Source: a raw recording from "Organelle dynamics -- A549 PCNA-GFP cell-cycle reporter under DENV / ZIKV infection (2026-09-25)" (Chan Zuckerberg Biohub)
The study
Live A549 human lung adenocarcinoma cells, endogenously tagged with PCNA-GFP, were left uninfected (well C2) or infected with Dengue (C3) or Zika virus (C4) at MOI 5, seeded at 70,000 cells per well, and imaged in 3D on the mantis correlative label-free and light-sheet microscope. There are 33 fields per condition.

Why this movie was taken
It is one Dengue field in a collection made to follow a cell-cycle marker and cell structure during infection; it was not chosen for what it shows. Left panel: PCNA-GFP fluorescence (white), an S-phase replication-focus reporter. Right panel: label-free phase of the same field, one plane. No channel reports which cells are infected. 91 frames, 30 min apart, from 3 to 48 h after infection; virus was added before filming began. 0.227 µm per pixel. The fluorescence is a projection that may not span the cells' whole depth, reduced in size, shown at gamma 0.55 with fixed contrast; the brightest parts can saturate. Bleaching, drift and focus are uncorrected. Fields of one well can overlap, so they are not independent replicates.

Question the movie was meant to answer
In a culture exposed to Dengue virus, how do the PCNA signal, cell division, and cell shape and number behave over time, if they change at all?

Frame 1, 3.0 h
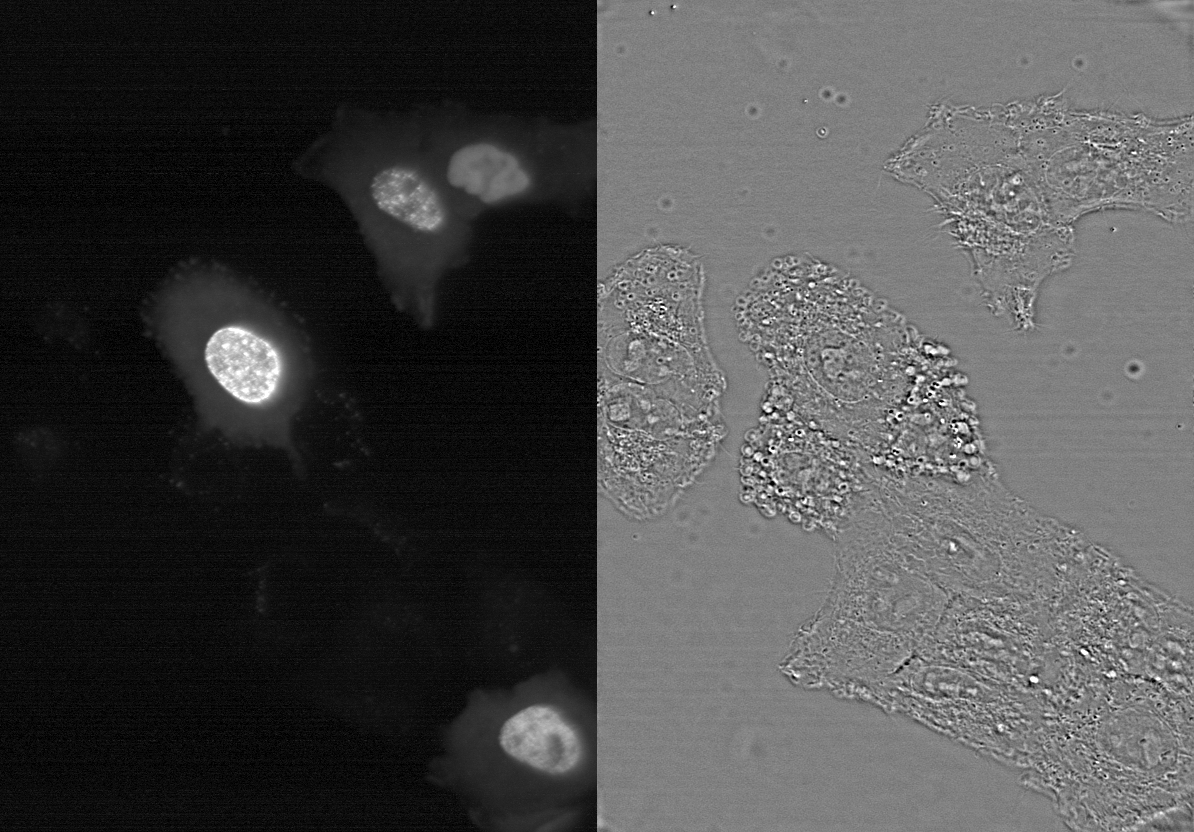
These A549 lung carcinoma cells carry a GFP tag on PCNA, the ring-shaped clamp that holds DNA polymerases on their template. In G1 and G2, PCNA is mostly spread evenly through the nucleoplasm. In S phase it gathers at replication sites, as fine foci early, around the nuclear edge and nucleoli in mid S, and as fewer, larger foci late. Dengue replicates its RNA in the cytoplasm, yet its NS5 protein can also enter the nucleus, at least for some serotypes (PMC5021334), and modulate splicing there (PMC5004807), so the nuclear cycle could be affected directly or indirectly. The movie can test whether the cycle continues and the cells stay intact, but not which cells are infected.

At 3 h the culture is sparse and out of step. Only four nuclei have clear PCNA-GFP, while phase shows many more cells, so most probably express little or no tagged protein. The central cell and one upper cell are replicating DNA: both nuclei are full of foci, and the central one's bright rim suggests mid S, though saturation may hide detail. The upper cell's lobed neighbour has even signal, fitting G1 or G2. The lower cell is grainy with dark, probably nucleolar, gaps, so its phase is uncertain.

Most cells are flat and spread, but two unlabelled ones beside the central cell are compact and crowded with vesicles or blebs, probably stressed. Similar cells occur in uninfected fields at 3 h, so this need not be viral.

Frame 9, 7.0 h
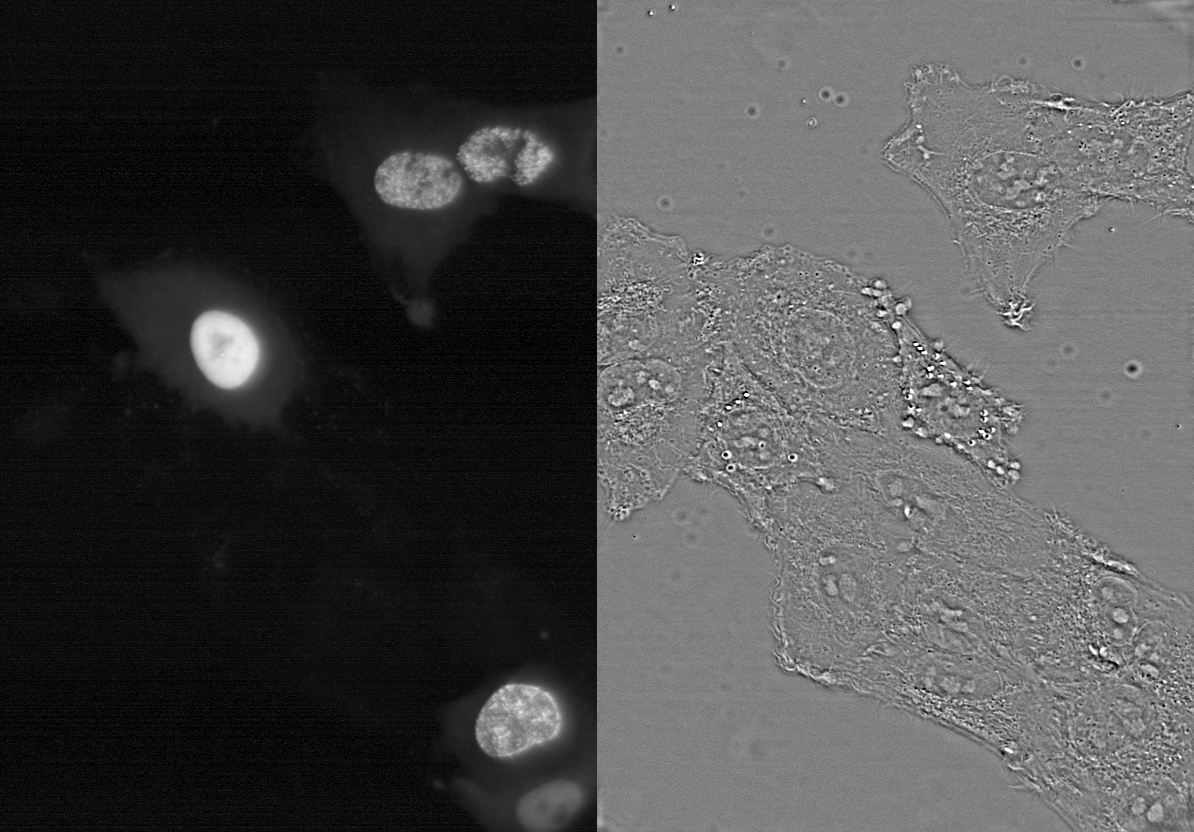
The replication programme is running forward, so DNA synthesis can still start and finish in this exposed culture. The central cell completes S phase: its PCNA shifts from a rim-marked mid-S pattern to fewer, larger foci by 5.5 h, as late-replicating, probably heterochromatic DNA is copied. By 6.5 h the clamp has mostly been released into an even nuclear pool with a dark nucleolar gap, fitting G2.

The upper cell's lobed neighbour does the reverse, its even signal breaking into many foci between 5.5 and 6.5 h. It entered S phase without dividing, so it was in G1. The upper cell itself is still replicating, in a larger, rounder nucleus. The lower cell now has distinct foci and a nuclear rim, supporting S phase, probably mid S.

The compact, vesicle-rich cells weaken my stress reading: one has flattened and the other has stretched out with fewer vesicles, probably recovering or still spreading after plating. No tagged cell has divided yet.

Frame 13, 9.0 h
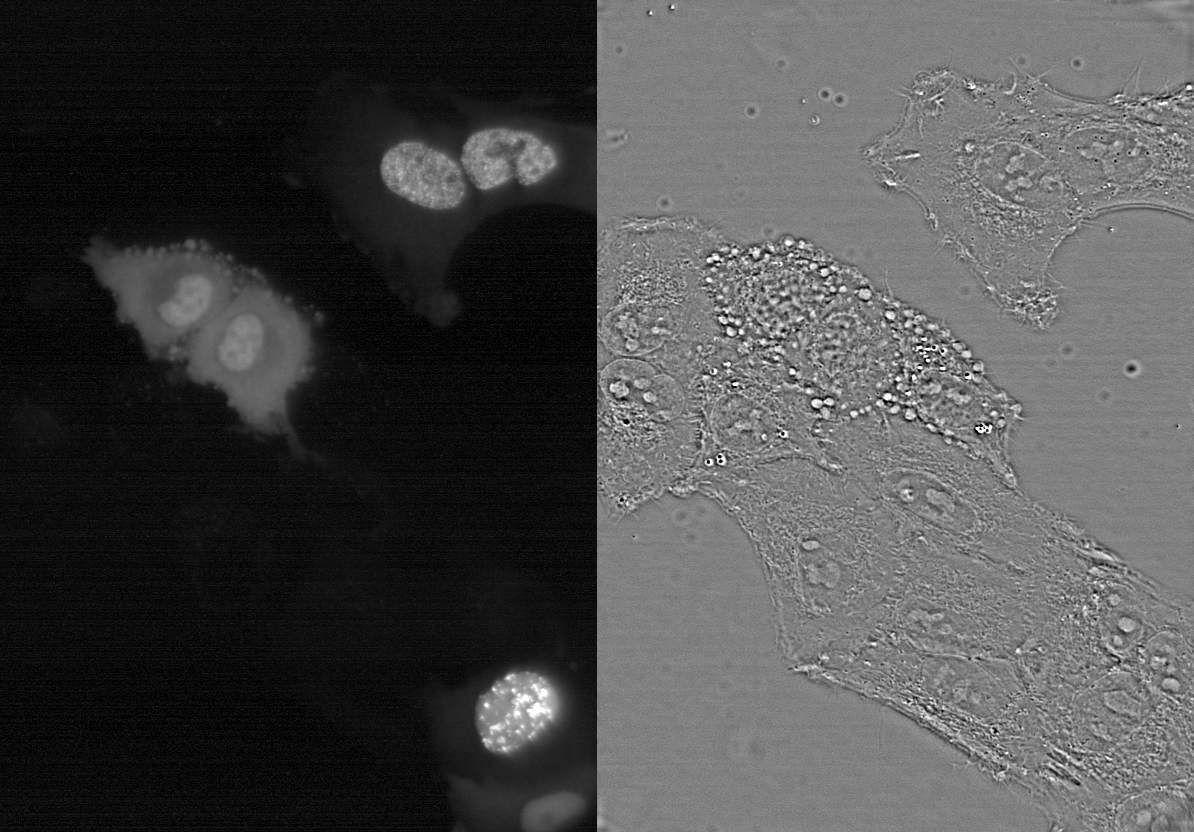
The central cell divides, confirming that its even PCNA marked G2 and showing that an exposed cell can complete mitosis. Its nucleus is intact at 7.5 h; by 8.0 h the cell has rounded up and PCNA fills it, so the nuclear envelope has broken down. The dark bar across its middle is probably the metaphase plate, with PCNA excluded from condensed chromosomes. Much of the dimming is probably dilution into the cytoplasm, not loss of protein. Two daughters lie apart by 8.5 h, and by 9.0 h both rebuilt nuclei are importing PCNA, though much remains cytoplasmic, as expected in very early G1.

The daughters' edges bear PCNA-filled blebs, probably from cortical contraction during respreading. The compact, blebbed neighbours seen at 3 h may therefore also have been recently divided cells.

The lower cell advances into late S, its foci becoming fewer, larger and brighter. Both upper nuclei keep many fine foci and are still replicating.

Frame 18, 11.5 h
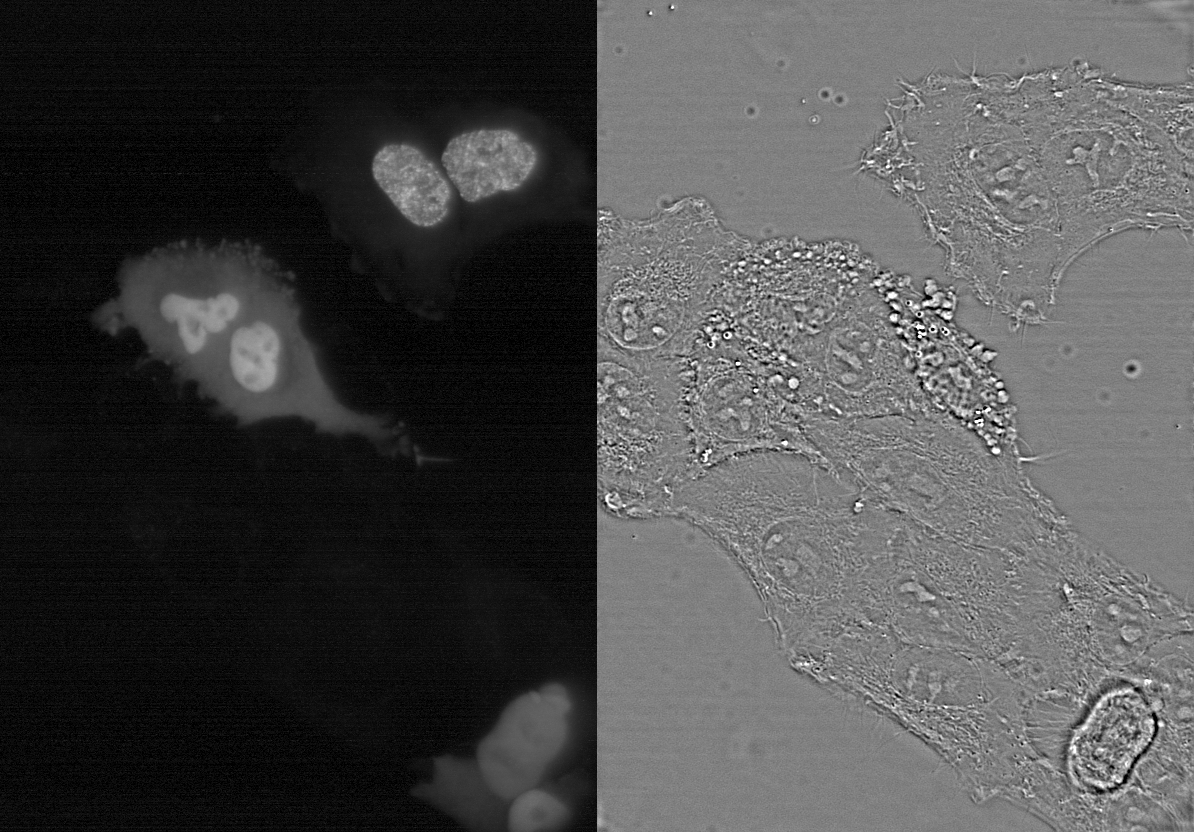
The lower cell finishes S phase and enters mitosis, a second sign that exposure has not blocked the cycle here. Its large late-S foci give way by 9.5 h to even PCNA with dark nucleolar gaps, marking G2. By 11.0 h the cell has rounded up on radiating retraction fibres and PCNA fills it, showing envelope breakdown. By 11.5 h it is elongated with a polar bleb, probably in anaphase or starting cytokinesis, though separate daughters are not yet visible. G2 lasted only about 1 to 2 h, much as in the central cell, so neither shows a G2 delay.

The central daughters import more PCNA and respread, one extending a protrusion tipped with fine processes. The other's nucleus becomes strongly lobed, perhaps through uneven envelope reassembly or missegregation; this need not be viral.

The unlabelled neighbour contracts again and blebs without dividing, weakening my recently-divided explanation for it. Both upper nuclei are still replicating, with many fine foci.

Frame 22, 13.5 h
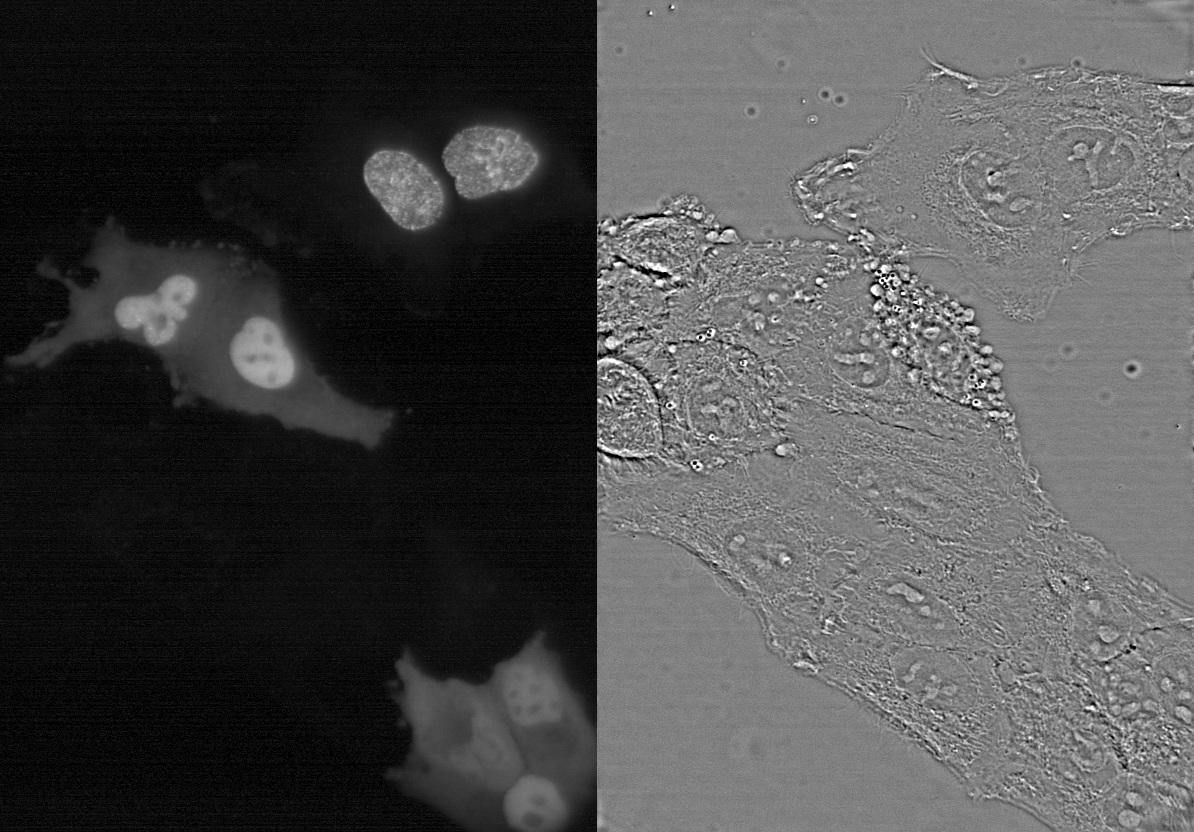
The lower cell completes division: by 12.0 h the rounded body has become two respreading daughters, parted by a dark, bleb-edged boundary. By 13.5 h one has rebuilt a nucleus that imports PCNA around dark nucleoli; the other's is faint and appears split into several profiles, so its envelope has probably reformed around scattered chromosomes. Division is not confined to tagged cells. An untagged cell left of the central pair rounds up at 12.5 to 13.0 h and by 13.5 h is elongated, with a dark line suggesting a cleavage plane, while its neighbour is now rounded, probably entering mitosis.

The central daughters lose most of their blebs and push protrusions in opposite directions, as expected once post-mitotic contraction relaxes. One nucleus stays lobed, so this is a lasting defect, not slow reassembly.

Both upper nuclei are still full of foci. The one already replicating at 3 h has spent at least 10.5 h in S phase. That is not unusual here: uninfected cells in the same experiment take about 14 to 15 h. The contracted neighbour keeps blebbing without dividing.

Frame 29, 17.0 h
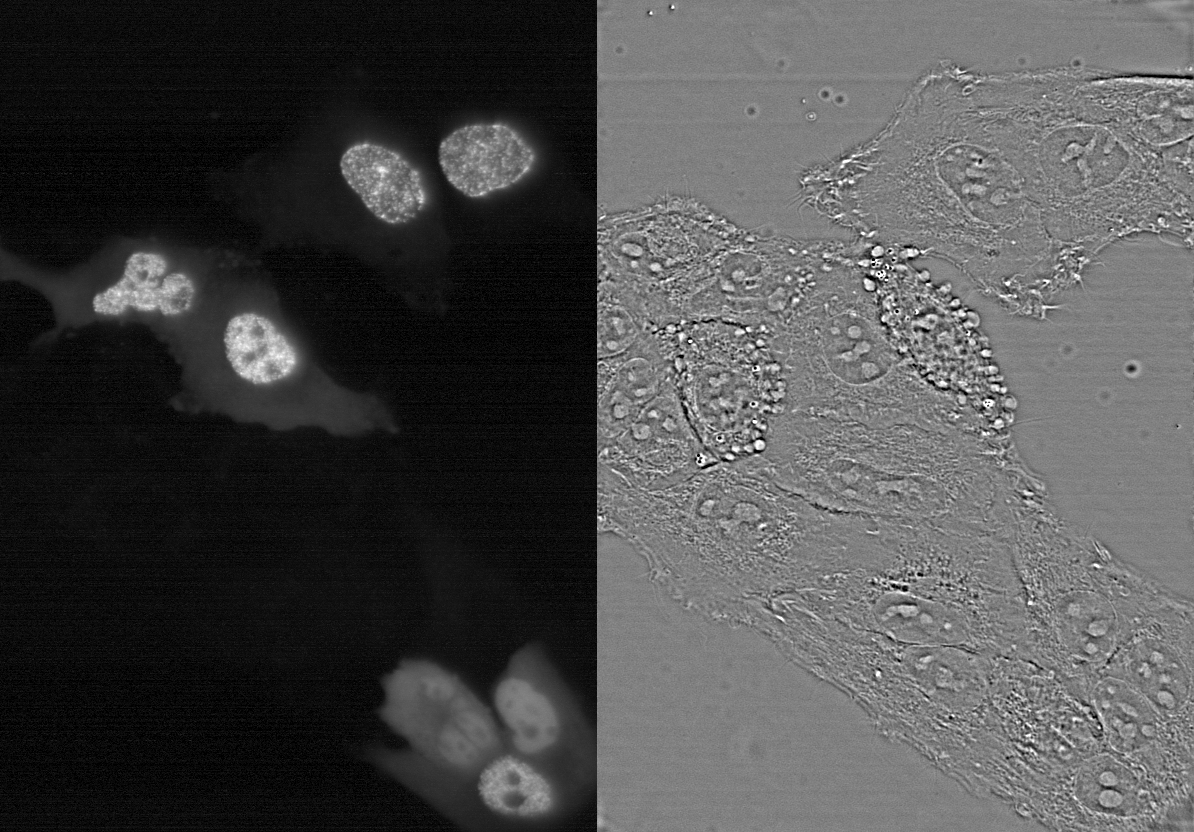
The two central daughters begin replicating DNA about 5.5 to 6.5 h after dividing, so exposed cells can run on into a second cycle. PCNA condenses abruptly into foci in the lobed nucleus at 14.0 h, and in its sister between 14.5 and 15.0 h. The lobes switch on together, as expected if they share one cytoplasm and its CDK signals; misshaping has not blocked S-phase entry. Another tagged nucleus, below the dividing pair, goes from even signal to foci by 15.0 h. Of that pair, one daughter has a single nucleus that concentrates PCNA strongly. In its sister, several small separate nuclei or lobes emerge from 14.5 h, each with nucleolar gaps and only weak import, fitting scattered chromosomes after a faulty mitosis.

The oval upper nucleus gains brighter rim and interior foci by 16 to 17 h, fitting progress toward mid S rather than arrest. The cell replicating since 3 h has now spent at least 14 h in S phase.

The untagged rounded cells flatten by about 15 h, and paired nuclei there fit completed division. Beside them, a second cell contracts and blebs with its nucleus intact, so it is not in mitosis; the cause is unclear. A cluster of small dark, probably fluid-filled vacuoles forms beside the intact nucleus of another untagged cell from about 14.5 h.

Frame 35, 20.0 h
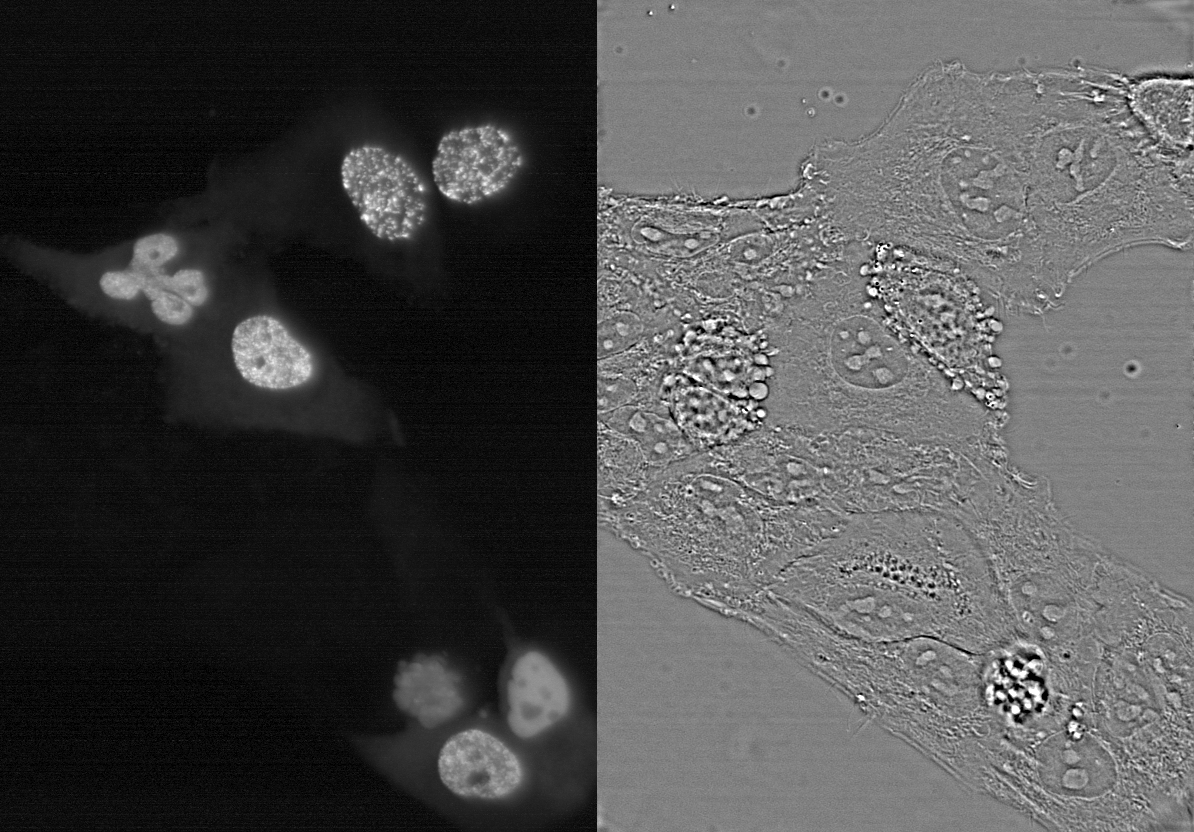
One lower daughter collapses, the first tagged cell to appear to die. Its PCNA had entered several small nuclei or lobes, but only weakly, so a faulty mitosis that scattered its chromosomes fits better than a slow exit. Between 18.0 and 18.5 h it contracts into violent blebs, and by 20.0 h it is a small, granular body, fitting apoptosis. Its sister survives with even PCNA. The mitotic error, Dengue or both could be responsible.

Division continues around it. An untagged cell below the central pair contracts by 18.0 h, forms two rounded bodies at 18.5 h and respreads by 19.0 h. The second blebbing cell becomes smooth-edged at 18.5 h, compact at 19.0 h and two bodies parted by a sharp boundary by 19.5 to 20.0 h, so its unexplained contraction preceded division.

Both upper nuclei reach fewer, larger, brighter foci, fitting late S and continued progress. The lobed nucleus loses its foci by 20.0 h, about 6 h after starting; without a clear late-S pattern, this could be rapid completion, halted replication or defocus. Its sister still replicates.

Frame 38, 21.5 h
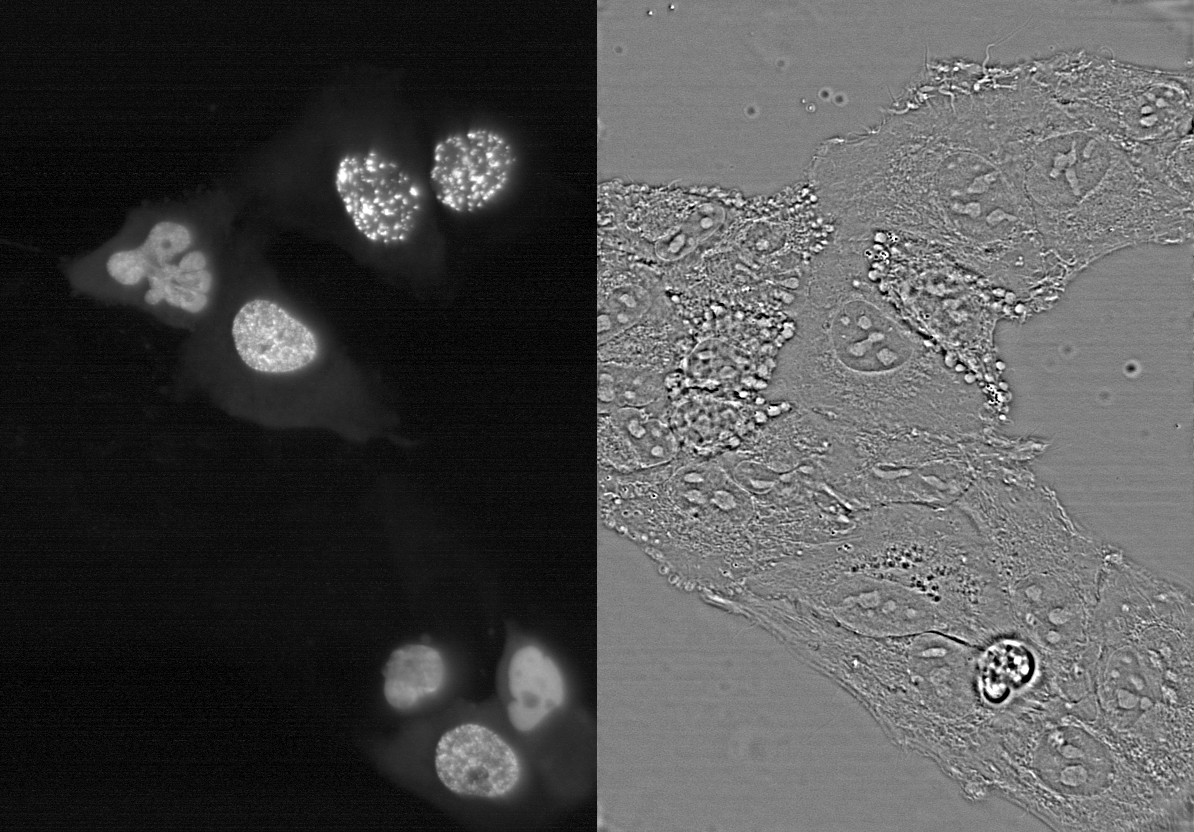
Both upper nuclei move deeper into late S phase. Their PCNA gathers into fewer, larger and brighter foci, as expected when replication machinery clusters on the last, probably heterochromatic, DNA. The one replicating since 3 h has now spent at least 18.5 h in S phase: slow, but not stalled. The normally shaped central daughter and the lower tagged nucleus also remain full of foci.

The lobed nucleus stays free of foci while its lobes and nucleolar gaps remain sharp, which makes defocus unlikely. It has either finished S phase unusually fast or halted replication. Its cell withdraws its long protrusion, leaving a thin fibre.

The dying daughter's many blebs merge into a few large, smooth ones. It still holds PCNA-GFP, so its membrane has probably not yet ruptured, fitting apoptosis over lysis. The untagged blebbing cell now looks like two adjacent, spreading bodies, supporting division, although its nuclei are unclear.

